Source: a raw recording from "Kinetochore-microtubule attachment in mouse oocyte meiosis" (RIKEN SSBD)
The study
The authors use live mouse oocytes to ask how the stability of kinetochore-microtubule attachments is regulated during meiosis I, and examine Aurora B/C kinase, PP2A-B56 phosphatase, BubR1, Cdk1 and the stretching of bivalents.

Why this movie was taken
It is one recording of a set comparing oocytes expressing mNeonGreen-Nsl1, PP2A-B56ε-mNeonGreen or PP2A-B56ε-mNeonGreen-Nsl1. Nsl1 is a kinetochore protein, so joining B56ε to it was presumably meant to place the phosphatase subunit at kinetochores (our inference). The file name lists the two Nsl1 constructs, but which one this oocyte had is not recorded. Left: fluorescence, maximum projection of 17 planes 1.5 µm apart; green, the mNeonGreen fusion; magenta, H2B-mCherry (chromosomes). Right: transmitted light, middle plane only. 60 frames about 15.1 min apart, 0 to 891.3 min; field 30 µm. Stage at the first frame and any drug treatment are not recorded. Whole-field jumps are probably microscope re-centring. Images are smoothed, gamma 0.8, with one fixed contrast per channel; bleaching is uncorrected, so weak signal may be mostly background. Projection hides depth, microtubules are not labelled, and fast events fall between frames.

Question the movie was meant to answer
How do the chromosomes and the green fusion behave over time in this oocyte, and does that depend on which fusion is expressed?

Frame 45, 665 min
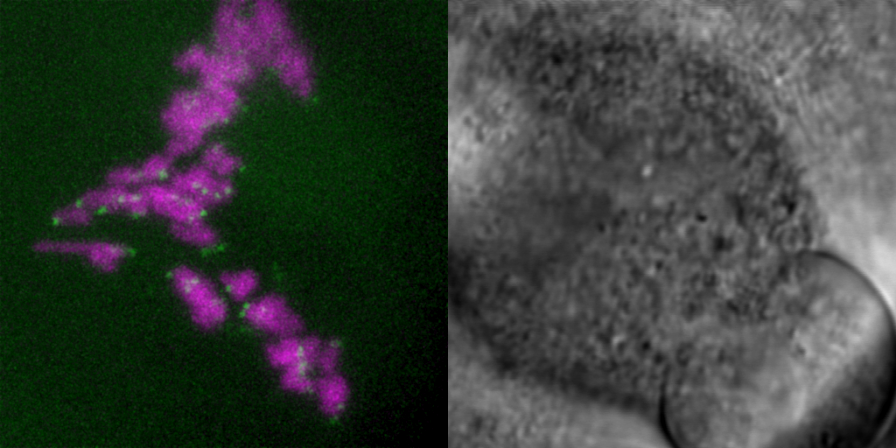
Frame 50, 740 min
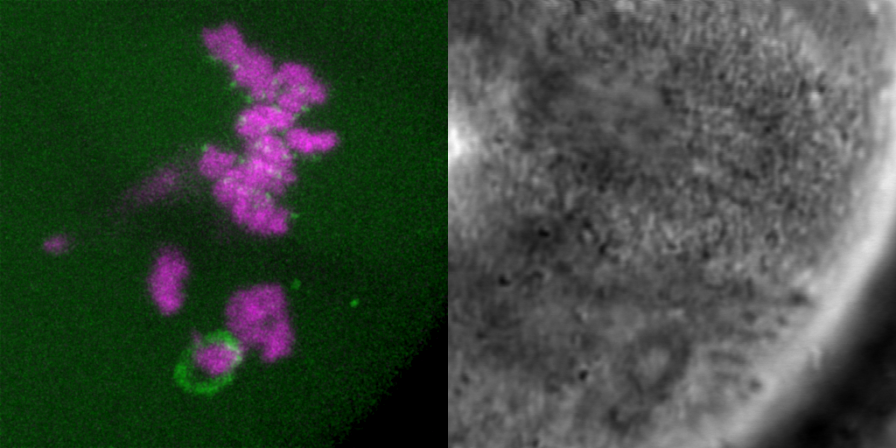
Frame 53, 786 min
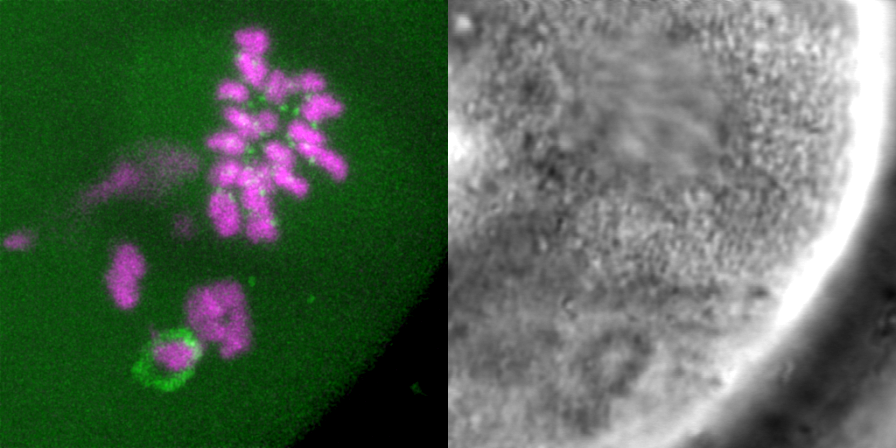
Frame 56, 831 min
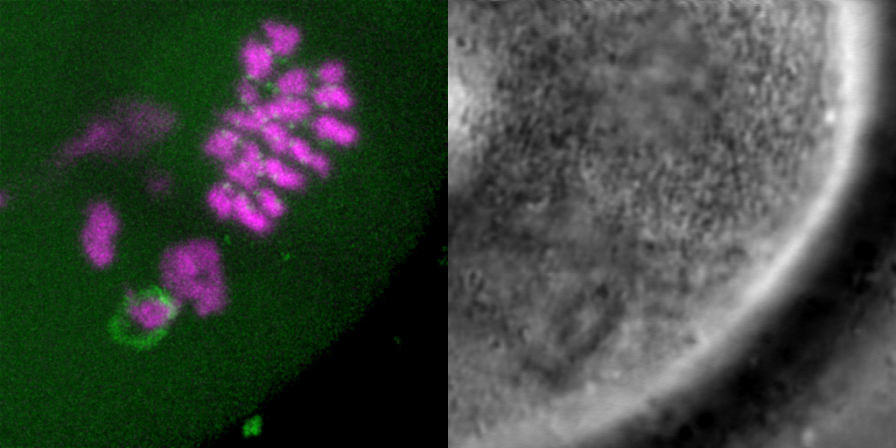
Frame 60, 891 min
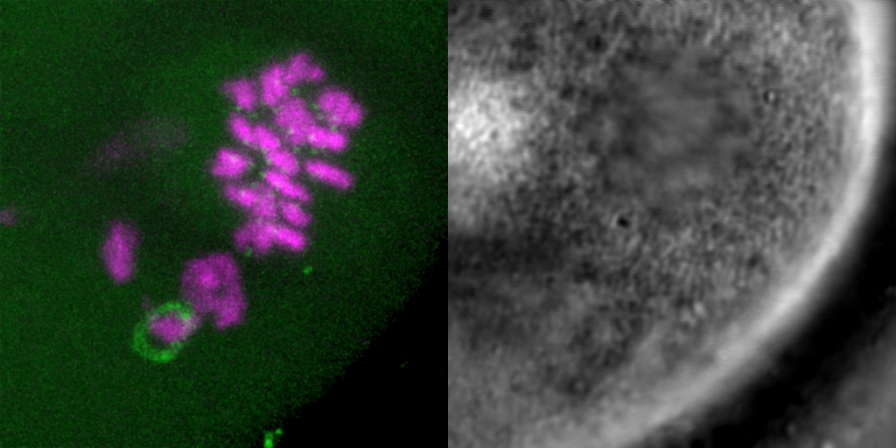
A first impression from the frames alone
A hollow shell of the fusion assembles around one condensed chromatin body and then stops growing. Frames: two diffuse arcs of fusion lie beside these chromosomes at 680 min. By 710 min a ring about 4.5 µm wide stands off a smaller condensed chromatin body, which sits inside without filling it. The ring lasts about 3 h to 891 min without clear growth and without visible H2B decondensation. A round outline appears there in transmitted light from about 740 min. Knowledge: a normal import-competent micronucleus would be expected to swell and decondense its chromatin, and a kinetochore protein should label a point rather than a standing-off shell. Inference: it could be an arrested or import-defective nuclear envelope around one chromosome cluster while dyads nearby stay in M phase, a membrane vesicle or annulate-lamellae-like structure binding the fusion, or a hollow protein condensate. Summary notes report similar bodies in two other oocytes of the set, so it may recur.

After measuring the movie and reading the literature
A glowing ring forms in one polar body
In one of four mouse oocytes filmed, about three hours after the first division, a fluorescent fusion protein that also marks kinetochores gathered in a ring around chromosomes in the small discarded sister cell, shortly before it vanished from the kinetochores there; what the ring is made of is untested.

What cannot be decided comes first. No single z-planes, membrane, lamin, pore, tubulin or midbody marker exists here, the construct is unknown, and the late ring was seen in 1 of 4 oocytes. A real closed-shell control failed.

After anaphase I one chromosome set stays on the meiosis II spindle and the other lies in a large first polar body. A dark cleft separates the two cytoplasms, and the ring is on the polar-body side.

The ring is real. It is absent at 665 min, granular but complete at 680 min, and present in all 15 later frames. Crest to crest it goes from 5.25 x 2.97 um to 3.77 x 2.65 um, so it contracts slightly. It first surrounds more than one chromatin body with kinetochore dots; later one compact body partly overlaps it. H2B area barely changes. A transmitted-light outline matches it in 11 of 12 frames from 725 min, but not in frames 46-48.

"Shell" is doubtful. The interior is about 5-9% of the rim from 710 min, against 34-72% in simulated evenly labelled shells and about 0% in simulated rings. The maximum projection could make a ring and chromatin at different depths look nested, and a patchy envelope is not excluded.

One further change is seen. Between 710 and 725 min, three in-focus polar-body masses go from 9 kinetochore puncta to 1, with the ring masked, while the meiosis II group goes from 30 to 29. H2B edges stay as sharp, so focus is an unlikely cause. I infer that the polar body left M phase; whether this is linked to the ring is untested.

In L21 and L15 the fusion gathers at the division site at anaphase I. This suggested a midzone/midbody-like ring, also because the chromosomes form a chain towards a bleb that disappears at 710 min. Against it, this oocyte showed no such body at its own first division, and the L21 body is filled (centre/maximum 0.49-0.92) while this ring is hollow (0.02-0.07). I keep that reading at about 30%, level with an aggregate or vacuole coat (30%) and partial envelope or pore-rich membrane (27%).

The record does not mention it and the paper could not be opened. The nearest opened work is the mouse meiotic midbody ring and cap (PMC10654508), which forms promptly at the egg/polar-body junction. Left as new are the lateness, the position inside the polar body and the chromosomes within. This is a lead from one cell.

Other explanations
1. Annular aggregate, vacuole coat or autophagic structure in an ageing polar body, about 30%. For: abrupt assembly, persistence, refractive outline, expressed protein; it could take up fusion released from kinetochores, though it is present before most of the loss. Against: it first surrounds chromosomes that still carry kinetochore dots.

2. Arrested or partial nuclear envelope, or pore-rich membrane, around one cluster, about 27%. For: surrounds chromatin, coincides with kinetochore loss, transmitted-light outline. Against: dark interior compared with simulated closed shells (the real control failed); wall about twice as wide as puncta; neighbouring masses have no ring. A patchy or open envelope is not excluded.

3. Chromatin above or below a ring rather than in it, about 10%. The projection cannot exclude it; against, ring and body stay together for 15 frames.

4. Imaging artefact, about 3%. Against: 15 consecutive frames, moves with chromatin, transmitted-light counterpart in 11 of 12 late frames.

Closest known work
Nearest opened: PMC10654508 (passages). Mouse oocyte meiotic midbody with a modified ring and a cap bulging towards the polar body; MKLP1-GFP is enriched from anaphase I onset, the cap is present at about 1 h and gone by 2 h 20 min, and signal remains between egg and polar body. Same: a ring-type structure, on the polar-body side, in this cell type. Differs, and so left as new: ours is inside the polar body, appears about 200 min after anaphase, surrounds chromosomes, and is labelled by a kinetochore or phosphatase fusion.

PMC7072534 (opened passages): review of PP2A-B56 in mouse oocytes; the passages returned describe no such ring.

Abstracts only, not opened: PMC3841192 (katanin ring inside the contractile ring, rat cells); PMC10979585 (KIFC3 moves from centromeres to midbody in mouse oocytes); PMC4671610 and PMC13180977 (annulate lamellae). None describes a late polar-body ring in its abstract.

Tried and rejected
Evenly labelled closed shell: disfavoured by simulation, not by a real control; the nucleolar-rim control failed because the automatic fit did not isolate the rim.

Focus loss as the cause of vanished puncta: not supported, since H2B edges stay equally sharp in the counted masses.

Chance outline in transmitted light: rejected in 11 of 12 frames from 49 at the 95% level, in 8 beyond the null maximum; not in frame 57, and no outline in 46-48.

'Same body in two other oocytes': rejected, different time and place and different filling.

Carried-over first-division midbody: none detected in frames 33-36.

Largest-blob measure: merges with spindle background in late frames, so used only for the first-division comparison. Two last searches on polar-body fate and trapped chromatin were refused because the limit was reached, so the literature check is incomplete.

Earlier puncta counts included the ring itself and are replaced by the masked counts.

